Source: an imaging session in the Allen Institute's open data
# A still grating, a moving code: activity jumps around a ring in mouse visual cortex

A pattern of stripes stands motionless on a screen, and several hundred neurons in a mouse's primary visual cortex respond to it steadily. Then, within a third of a second, many of them start to fall quiet and others take over. Nothing on the screen has changed.

In this recording such jumps were counted 77 times. They occurred under vertical stripes, mostly when the mouse had broken its run, and they carried activity from one place to another on a ring of possible patterns. The likeliest explanation is that these cells report exactly where the stripes fall on the retina, and that the mouse was moving its eyes sideways. No eye positions were available, so the ring and the jumps are measurements, while the eye movements are an inference.

## The circuit and the experiment

Primary visual cortex receives signals from the eye by way of the thalamus, chiefly in layer 4, which feeds layers 2 and 3 above it. Many of its neurons prefer edges of one orientation. The textbook "simple" cells also care where the light and dark bars lie, a property called spatial phase. "Complex" cells accept the bars in any position.

This four-month-old female mouse carried the calcium indicator jGCaMP8s in excitatory and inhibitory neurons alike, tethered to ribosomes to keep it in the cell bodies. Eight planes, from 40 to 320 µm deep in a column 400 µm wide, were imaged 9.5 times a second and yielded 3,957 neurons. The sparse top plane is probably layer 1, and the planes from 80 to 200 µm layers 2 and 3. Small, crowded cells at 240 and 280 µm look like layer 4, though these depths are shallow for it. Larger ones at 320 µm may mark the top of layer 5. Responses are given as fractional changes in fluorescence (ΔF/F).

The session was the opening stage of training on a change-detection task, in which a static grating turns by 90° and water arrives whatever the mouse does (Garrett and colleagues, eLife, 2020). The grating turned 121 times in 15 minutes, holding still for about 6 to 11 seconds between turns. It took four angles. By the usual convention, 0° and 180° are vertical, and 90° and 270° horizontal. The two members of each pair, called twins here, share an orientation and presumably have their light and dark bars swapped. Five minutes of grey screen came before and after, and ten showings of a 30-second film ended the session.

The mouse, head-fixed on a disc, was a tireless runner. It was moving 87% of the time, and its median speed was 34 cm/s.

## Four gratings recruit four populations

A circuit that cared only about orientation would give two patterns of activity. This one gave four, and kept them up for as long as the stripes stayed. Roughly four to six seconds after a turn, 83% of cells still distinguished among the gratings, where chance would give 1%. More than half of these did so only through small rises, or dips below their grey-screen level.

Twins were treated almost as unrelated pictures. The average pattern evoked by a grating correlated at about 0.95 with itself on other trials. With its twin it correlated at only 0.23 for vertical stripes and −0.10 for horizontal ones. Among 1,392 strongly driven cells, 90% gave the twin less than half the response they gave their favourite.

The code was sparse. Each grating lifted 9 to 15% of cells more than 0.1 above their grey-screen level, and the most active tenth carried about 70% of the summed increase. It was also stable, provided the mouse was running. Of 828 cells that responded strongly in the first third of the task, 89% had the same favourite in the last third.

The sustained response therefore seems to belong mainly to simple-like cells, whose separate light- and dark-preferring zones fit one placement of the bars and are opposed by the reverse.

## Under vertical stripes, activity lies on a ring

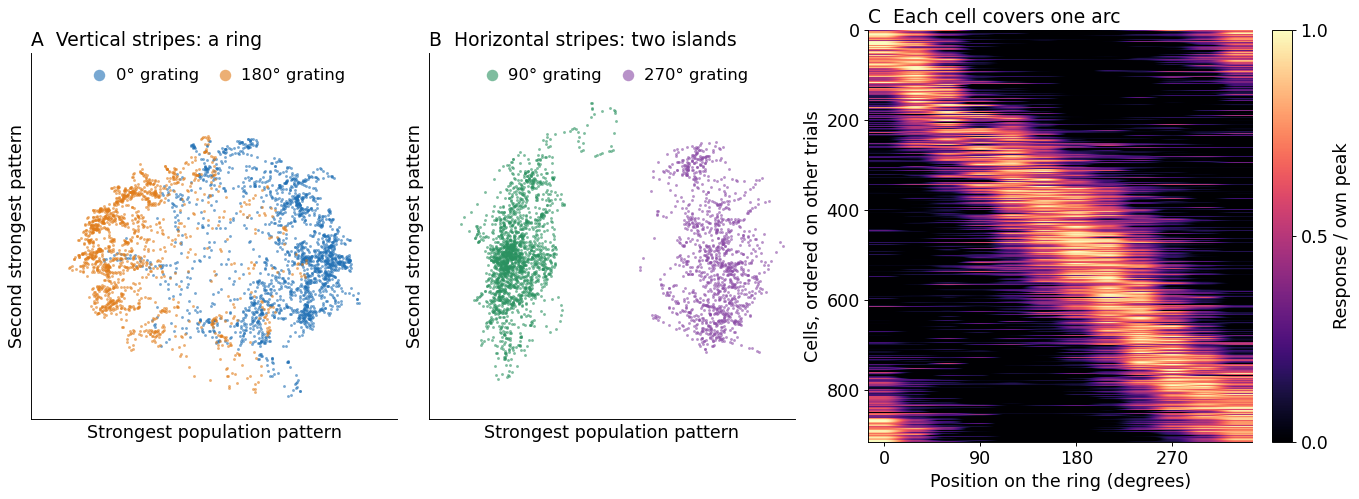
Each dot in panels A and B is one moment of population activity, at least 1.5 seconds after a turn, placed according to the two patterns that vary most. The horizontal twins form two separate islands. The vertical twins occupy opposite sides of a ring, whose two patterns hold about a fifth of the variance, but they also spread around it. Two pictures on the screen produced a whole circle of states in the cortex.

Single cells divide this circle among themselves (panel C). In all, 915 cells, or 23% of those recorded, responded strongly at some position. On average a cell covered about a quarter of the ring, and every eighth of the ring had between 82 and 156 cells. At the position opposite their best, 69% dropped below their grey-screen level. Ring position, read from other cells, predicted 26% of these cells' moment-to-moment variance on held-out trials. Knowing which grating was on the screen predicted only 12%.

These cells were commonest in presumed layer 4, where they made up 38% of neurons, against 16% in layers 2 and 3. In those upper layers the ring was too faint to dominate activity. Yet the whole column moved as one. A readout trained on cells at 80 to 200 µm gave the position held by the deeper cells with a median error of about 4° of the ring, again on held-out trials. The grating's identity alone left an error of 32°.

The ring was not laid out as a map. Cells 15 to 30 µm apart had preferences barely more alike than those of distant cells, so a shared glow from surrounding tissue cannot account for their tuning.

A ring is what a population of simple cells should produce if stripes slide across the retina. Each small shift favours a new set of cells, and a shift of one full stripe cycle returns to the first set.

## Activity holds still, then jumps

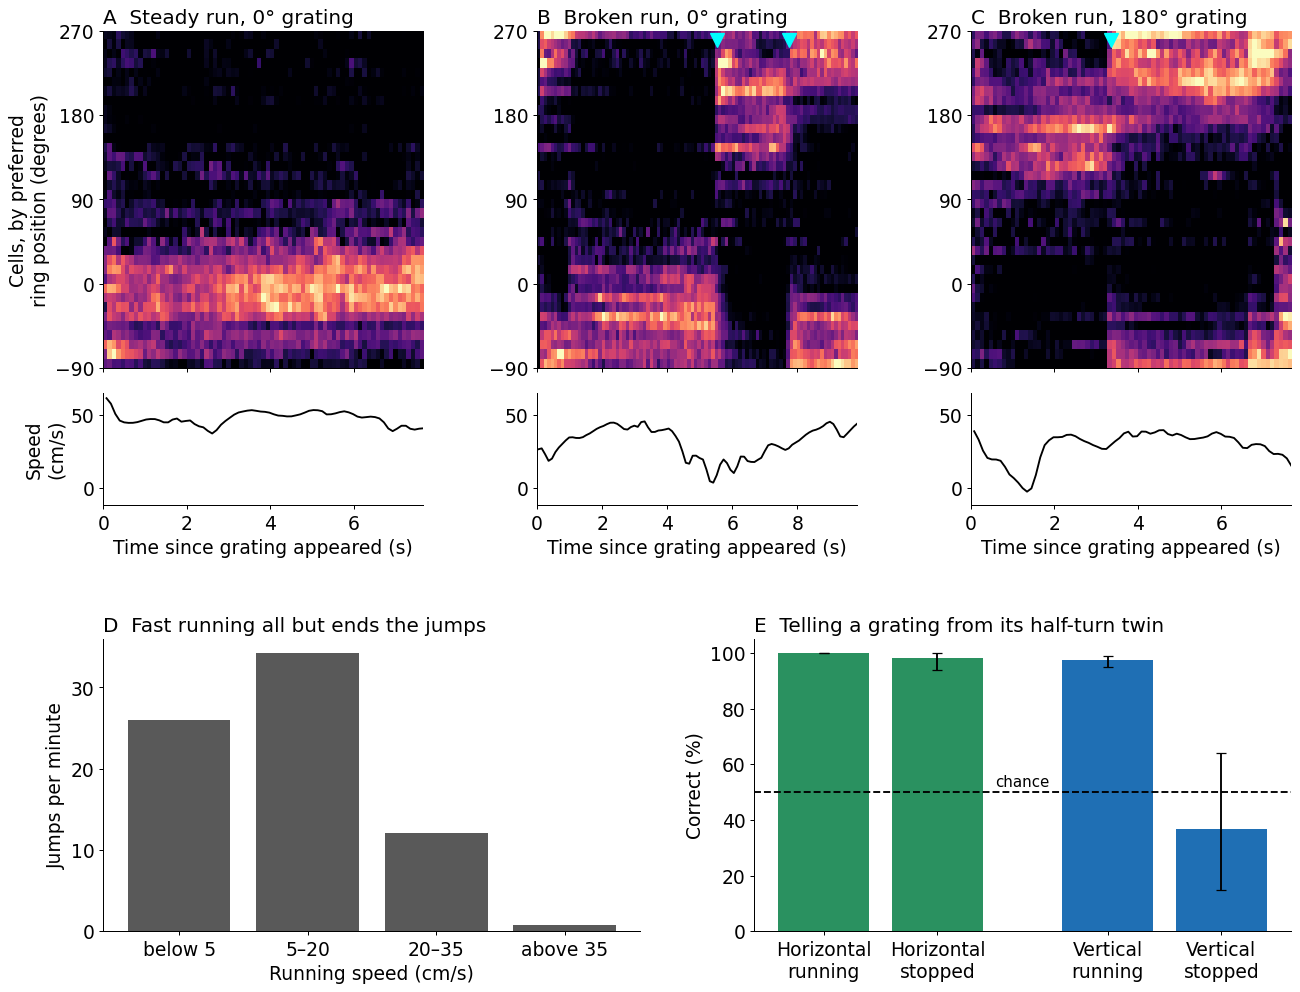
Panels A to C show three single presentations, with cells stacked by their place on the ring and brighter colours for more activity. In A the mouse runs steadily and one band of cells stays on. In B the mouse falters, and activity leaps to the far side of the ring, to cells that normally signal the twin. Arrowheads mark counted jumps; those close to a turn of the grating were left out.

In six minutes of unchanging vertical stripes, the population made 77 jumps of more than 30°, spread over 41 of 61 presentations. The median jump was 84° and was largely complete in 0.3 seconds. Between jumps, the position typically moved only 3° in 0.6 seconds. Upper and deep cells jumped in the same direction 96% of the time.

On average, a jump brought a burst of activity about half as large as that caused by a real turn to vertical stripes. The cells that joined in resembled those excited by the arrival of vertical stripes (correlation 0.58) more than horizontal ones (0.24). The cortex behaved as though it had been shown a new vertical grating.

Jumps depended steeply on behaviour (panel D). They came 30 times a minute at speeds below 20 cm/s, and about once a minute above 35 cm/s. Typically the mouse had slowed and was picking up speed again. Half a second before a jump it averaged 11 cm/s, against 25 cm/s at the same point in vertical trials generally. Three-quarters of jumps came within four seconds of a turn and its water, but later ones depended on speed just as steeply. Licking was not required, since 29 jumps had no lick within a second.

## Stopping scrambles the code for vertical stripes only

The wandering has a cost (panel E). While the mouse ran, the momentary population pattern identified which twin was showing 98% of the time for vertical stripes and 100% for horizontal ones. When it stopped, the same patterns still worked for horizontal twins, at 98%. For vertical twins they fell to 37%, indistinguishable from guessing. That estimate rests on just 37 seconds of standing, and its plausible range is 15 to 64%. About half of that time fell in the first 12 trials, and later stops alone gave 55%. Orientation itself, vertical against horizontal, was read without error in both states.

Sideways eye movements would explain this. Head-fixed mice are known to make rapid, mostly horizontal eye movements, which accompany attempts to turn the head (Meyer and colleagues, Current Biology, 2020). Such a movement carries vertical bars across a cell's receptive field, but slides horizontal bars along their own length and changes little. Fixations would give the plateaus, and saccades the jumps. If the stripes had the 25° period published for the next training stages, the median jump would need a gaze shift of about 6°, or more if whole cycles were skipped.

The duller explanations fit poorly. Movement of the brain or a general change in arousal should disturb horizontal and vertical codes alike. The focal planes drifted by less than 1 µm from start to finish, and the ring was just as evident in uncorrected fluorescence. A running signal simply added to the cells would push both twins' patterns the same way. Instead, in the seconds after a reward, both twins rotated in the same sense around the ring, in 25 of 34 and 21 of 26 trials. Because they sit on opposite sides, this requires opposite changes in activity, as a shift of the image would produce.

Two results limit the account. The offset at the end of one vertical grating did not reliably predict the offset at the start of the next (correlation about 0.2), although a lasting gaze position might have carried over. And stopping did alter the horizontal patterns, which correlated at only about 0.7 with their running versions. Behaviour probably changes the cells' responsiveness as well as their view.

## Fading cells hand over to building cells

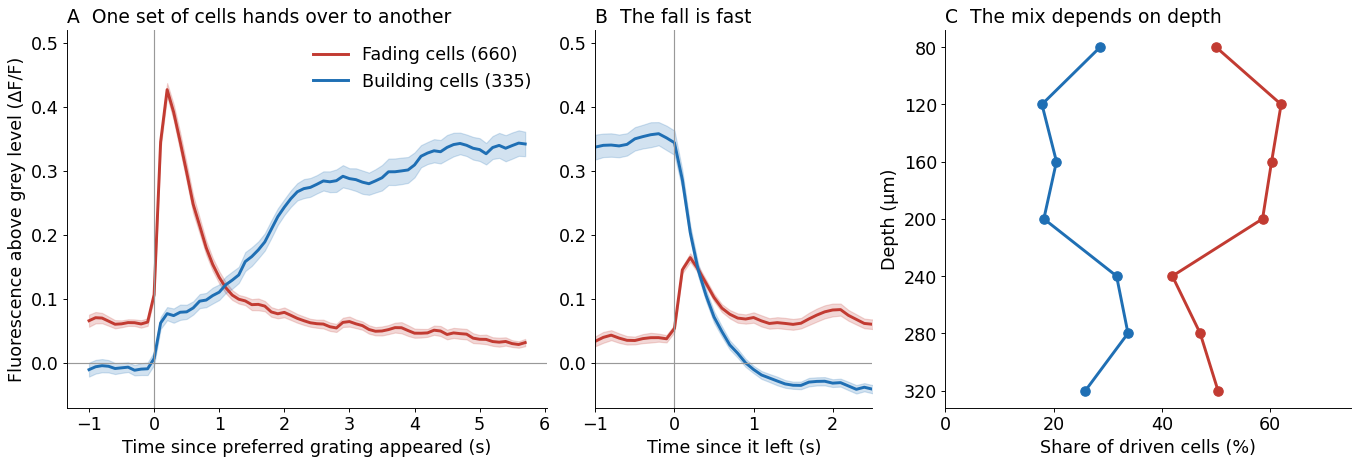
Horizontal stripes, free of these jumps, reveal how cells treat an image that simply stays. Of 1,281 cells driven by them, 52% faded to less than half their opening response and 26% more than doubled it. The rest lay along a continuum between. A cell's place on that continuum was highly repeatable, correlating at 0.94 between separate sets of trials.

On held-out trials, fading cells averaged 0.34 in the first 0.6 seconds and 0.04 after 3.5 seconds. Building cells went from 0.08 to 0.33. The two groups crossed at about one second (panel A), so the turn and the lasting picture were signalled largely by different neurons.

Building cells took 1.5 seconds to reach half their plateau, but lost half of it within 0.3 seconds when the grating left (panel B). A merely sluggish indicator would be slow in both directions. Even so, spiking inferred from the traces rose by only about 40%, so accumulating calcium may exaggerate the climb.

The climb was not just the mouse resuming its run after drinking. Building cells reached 0.39 on trials of unbroken running, and still climbed to 0.23 when the mouse stayed nearly still. Fading cells opened with almost the same response on both kinds of trial.

Building cells made up 33% of driven cells in presumed layer 4 and 19% at 120 to 200 µm, where fading cells dominated at 60% (panel C). The input layer may therefore lean more towards the lasting picture than the layers above it. The difference is one of degree, however: fading cells were the largest group at every depth shown, and the 80 µm plane breaks the trend with 29% building cells.

Similar depressing and sensitising responses to drifting gratings have been traced to the balance of inhibition from parvalbumin and somatostatin interneurons (Heintz and colleagues, Nature Communications, 2022). The same circuits may act here on a motionless image, but this recording cannot identify cell types.

## The response to a turn outlasts the licking

After licking freely through the first ten turns, the mouse licked after 56 of the next 63, typically starting at 0.9 seconds. It then all but gave up, licking after only 6 of the last 48. It still braked briefly, from about 40 to 31 cm/s.

The cortex responded long before the tongue, rising within about 50 ms and peaking near 150 ms. This opening burst shrank gradually, from a population average of 0.065 early in the task to 0.046 late, while sustained activity barely changed. Once time, speed and grating were allowed for, licking made no detectable difference (−0.001, with a standard error of 0.003), though the lick-free turns were nearly all late ones. A dip in average activity just over a second after the turn also outlasted the licking.

At this stage the opening response looks like a visual signal undergoing slow habituation. A reward signal is not excluded, because every turn brought water and the two cannot be separated.

## A trace of the ring is there before the task begins

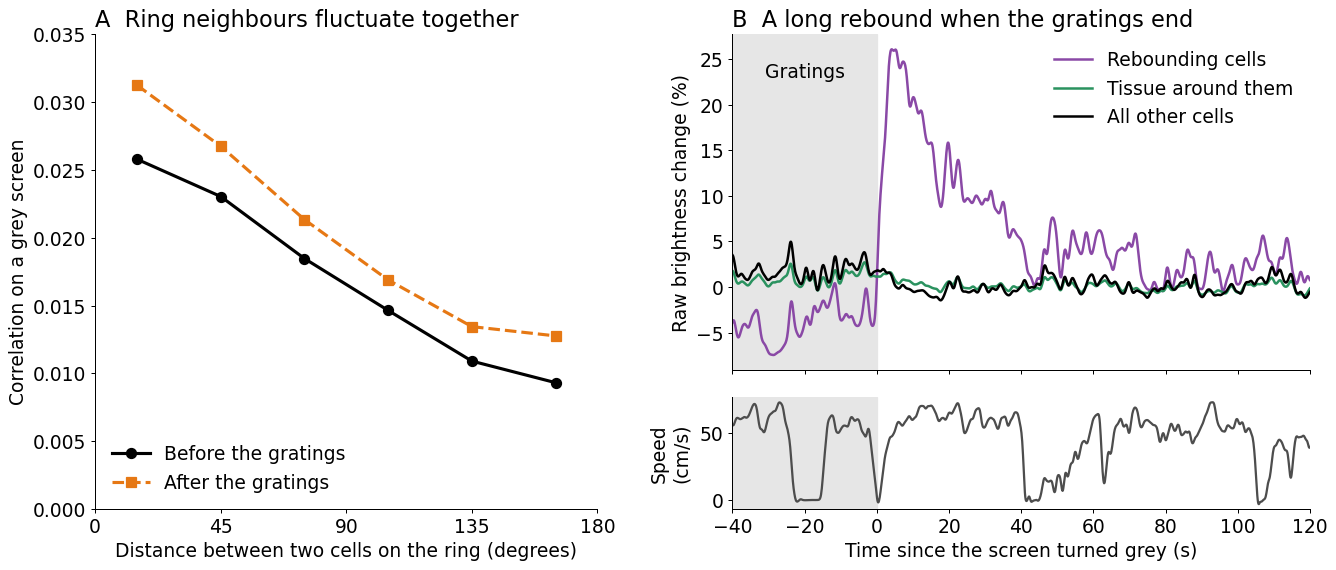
On the grey screen, neurons were mostly quiet. The median cell produced about one large calcium transient a minute, 0.6 in height and 0.6 seconds wide, and 12% produced none in ten minutes. The median rate rose to 1.7 a minute with gratings and 3.4 with the film.

This sparse activity already reflected the ring (panel A). Before the session's first grating appeared, cells that would later be ring neighbours correlated at 0.026, and cells destined for opposite sides at 0.009. The difference is small, but about seven times the largest produced by shuffling the cells' positions. It survived allowance for running speed and overall activity. After 15 minutes of rewarded gratings both values were a little higher, at 0.031 and 0.013, with much the same gap between them.

The session therefore did not create this arrangement. Cortical neurons with similar responses are known to connect preferentially, within and across layers (Ding and colleagues, Nature, 2025). Such wiring, or shared thalamic input, probably underlies it.

Running had an unexpected sign on grey. Although locomotion is known to boost visual responses, 19% of cells were more active at lower speeds in both grey periods, and only 5% at higher speeds. This mouse hardly rested, so the comparison is mainly between slow and fast running. In the second grey period, activity averaged 0.05 at 5 to 35 cm/s and 0.03 above 50 cm/s, and was at least as low in ten seconds of true stillness. A guess is that interruptions of a run brought eye and body movements that excited the cortex more than steady running or rest did.

## Some cells rebound for tens of seconds

When the gratings ended, most cells settled, but about 3% became more active than in any other stretch of grey (panel B). Their raw brightness rose by 26%, peaked after about 5 seconds and had halved by 15 to 20 seconds. The drop to baseline near 40 seconds coincided with the mouse stopping, and a weak tail lasted to about 70 seconds. The tissue around them changed by less than 2%. They were commonest in the deepest plane, at about 5% of cells.

As a group, these cells had been held below their grey-screen level by the final grating, and by its earlier showings. Release from inhibition, or an afterimage of the last stripes, could explain their rebound. The evidence is weaker than for the other findings: it happened once, and the cells were picked for showing it. A surge of the same height in about 200 other cells opened the recording. Those cells later favoured one horizontal grating, so they may have been reacting to something the mouse saw before imaging began.

## What this column tells us

In this one mouse, primary visual cortex kept a precise, lasting and position-specific record of a still image. Among the ring's cells, about 40% of what looked like trial-to-trial unreliability under vertical stripes was orderly movement around the ring, shared across layers. An average over trials would have suggested that vertical-preferring cells lose their selectivity when the animal stops. Moment by moment, they more probably remain faithful to an image that has moved on the retina. If so, a mouse learning this task must come to tell changes in the world from the similar bursts caused by its own eyes.

